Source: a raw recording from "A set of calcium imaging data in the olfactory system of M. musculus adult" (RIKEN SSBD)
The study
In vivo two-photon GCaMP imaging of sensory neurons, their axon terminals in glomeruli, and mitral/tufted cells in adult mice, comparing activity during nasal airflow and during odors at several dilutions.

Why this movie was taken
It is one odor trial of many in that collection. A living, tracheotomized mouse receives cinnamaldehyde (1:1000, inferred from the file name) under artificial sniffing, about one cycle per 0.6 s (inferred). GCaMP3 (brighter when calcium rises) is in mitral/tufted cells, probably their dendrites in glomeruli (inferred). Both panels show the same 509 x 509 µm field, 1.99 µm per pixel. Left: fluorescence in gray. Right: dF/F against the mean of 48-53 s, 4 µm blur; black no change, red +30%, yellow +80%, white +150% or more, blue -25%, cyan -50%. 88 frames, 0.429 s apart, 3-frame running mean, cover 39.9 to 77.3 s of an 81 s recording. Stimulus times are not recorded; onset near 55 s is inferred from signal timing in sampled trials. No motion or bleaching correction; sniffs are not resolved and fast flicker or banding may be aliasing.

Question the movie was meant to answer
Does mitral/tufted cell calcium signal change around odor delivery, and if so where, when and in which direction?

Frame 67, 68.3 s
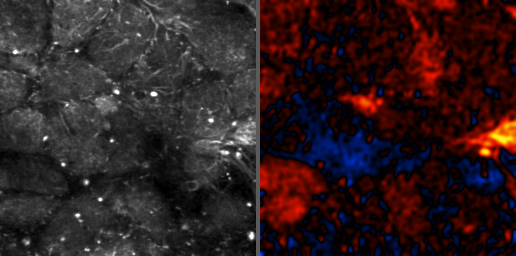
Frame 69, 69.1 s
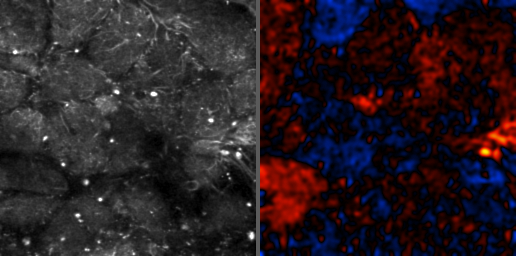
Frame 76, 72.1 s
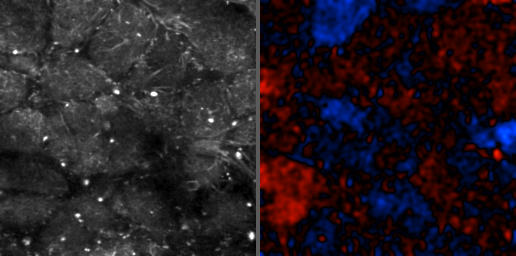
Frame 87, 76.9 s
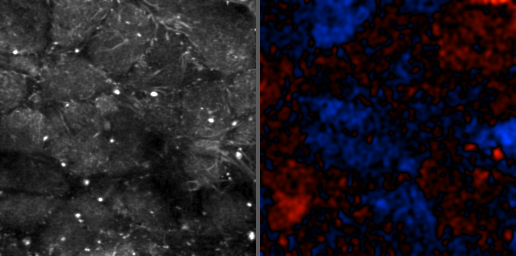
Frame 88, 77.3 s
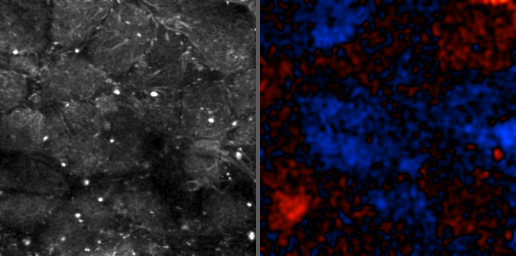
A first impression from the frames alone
A glomerulus nearly silent during cinnamaldehyde gains calcium when the odor response ends. Seen: the tufts stay near reference through the odor, rise to about +14% at 68.3 s and +16% at 69.1 s inside a sharp border, then fade over about 8 s. They rise just as most excited glomeruli collapse. The earlier notes report the same behaviour in two repeat trials. Slow calcium clearance cannot explain it, because there was no comparable odor-time rise to clear. Inference: release from odor-time inhibition of the tufts or their axon terminals, post-inhibitory rebound, or a different receptor drive as concentration falls. There was no clear preceding decrease, so any inhibition would have to be hidden by a low calcium floor or be balanced by excitation.

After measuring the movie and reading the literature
A smell-processing unit brightens when odor ends
In one mouse, one glomerulus (a ball of nerve endings) showed little or no brightening during cinnamaldehyde, then brightened as its neighbors' odor responses collapsed, in 3 of 3 repeat trials; such odor-off responses are already known, and the cause here is untested.

What these movies cannot show comes first. Odor duration never varies, there is no blank and no recording of sensory input, so the cause of this response is untested and its lock to odor end, rather than to a valve or trial clock, is inferred from its neighbors.

What is seen: most responding glomeruli brighten near 55.5 s and collapse between 67.3 and 68.8 s. One dim oval glomerulus at the left edge rises instead, in 3 of 3 trials, with half-rise at 67.6-67.8 s and peaks of 17.7, 22.4 and 17.2%. Its border is sharp and its own position beats 1287 shifted copies of the same region. A few smaller spots show weaker offset rises, so it is dominant rather than unique.

Could processing have made it? The 3-frame mean blurs timing by about 0.4 s but cannot create a rise of 10 points or a climb lasting seconds. The color scale depends on a baseline and an unsubtracted pedestal: changing the baseline moves the later signal by at most 1.4 points, while the pedestal leaves true size uncertain between about 16 and 57%. The gray panel shows the same rise. There is no projection. The excerpt ends at 77.3 s, before full return in any trial. Focus change cannot be excluded formally.

Several measurements go against a simple release from inhibition. A real decrease appears in 1 of 3 trials (Cinnamaldehyde_1, -5.7%, or -16% in gray), while the others read +1.9% and 0.0%. A slow climb precedes the steep rise in 3 of 3. The peak exceeds rest. A nearby glomerulus suppressed during odor does not rebound above rest in any trial. I had supposed that stray light hides a decrease; the flicker test gives it no support. In favor are the timing, the one clear decrease, a possible calcium floor, and three excited glomeruli that fall 8-17% below rest afterward. I put circuit release with overshoot at 45% and an offset response already in sensory input at 35%; the latter is encouraged by the report that M/T suppression usually mirrors glutamate input (PMC8059884).

The kind of event is known. A 2026 study of M/T dendrites in mouse glomeruli describes offset sub-populations, uses trans-cinnamaldehyde in one panel and proposes released inhibition (PMC13066794). A 2013 study counted OFF responses in 2% of 91 glomerular regions (PMC3578271). What remains is a single clean example under artificial sniffing, itself inferred from the label, which would make a sniff burst at odor end (PMC3610170) an unlikely cause. The probable source paper could not be opened.

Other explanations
1. OFF response already present in sensory input (receptor antagonism or inverse agonism, depolarization block, or a concentration window as vapor falls): about 35%. For: it needs no net odor-time suppression, fitting 2 of 3 trials and the slow climb; PMC8059884's abstract reports that M/T suppression nearly always accompanies suppressed glutamate input. Against: nothing direct; no input recording.
2. Locked to trial time or to an airflow or valve pressure change: about 12%. For: duration constant, no stimulus trace, no blank. Against: coincides with neighbor collapse in 3 of 3 trials and is confined to few sites; neither excludes a valve effect.
3. Another circuit source, such as spontaneous or top-down drive: about 6%. Against: same time and pattern in 3 trials.
4. Slow clearance or neighbor light leak: about 1%. Neighbors fall while it rises.
5. Motion, focus or display artefact: about 1%. Shift test, sharp border, gray and color agree; axial shift untested.

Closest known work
Nearest: PMC13066794 (opened, passages read), iScience 2026. GCaMP6f in M/T dendrites of mouse glomeruli: distinct onset and offset sub-populations, anticorrelated ON and OFF patterns, rebound excitation after suppression discussed, release of inhibition proposed; one panel includes trans-cinnamaldehyde. Same: compartment, cell type, phenomenon, proposed cause. Differs: awake, head-fixed, 5 s odor, 1:10 then about 1:100 dilution; here tracheotomized, artificial sniffing (inferred), about 12 s odor.

PMC3578271 (opened, passages), 2013: OFF responses in 2% of 91 responding glomerular regions; in OFF juxtaglomerular cells latency followed odor duration. Differs: indicator not restricted to M/T cells, as I understand the preparation.

PMC8059884 (opened, passages): glutamate input and M/T calcium; suppression mirrors input. No offset overshoot seen in the passages read.

PMC3610170 (opened, passages): sniff bursts at offset can produce apparent offset responses in awake mice.

PMC7335155 (opened, passages): antagonism and inhibitory responses in sensory neurons; no offset test seen.

PMC5719977 (opened, passages): history-dependent mitral responses; nothing closer found.

Left as new: only that one glomerulus shows it under artificial sniffing, if that label is right.

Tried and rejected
Rejected as causes: lateral shift, noise, field-wide rise, slow clearance, light leak as source of the rise, repeated frames, baseline choice. Also rejected: my own idea that neighbor light leak hides a decrease in two trials. Bright leak is visible in a vessel and a dark gap, but the flicker slope into this glomerulus is about zero with inconsistent sign. Not run: sniff-rate modulation, because the 3-frame mean suppresses the alias. Cannot be run: odor duration, blank, sensory input, GABA block, axial-shift channel.

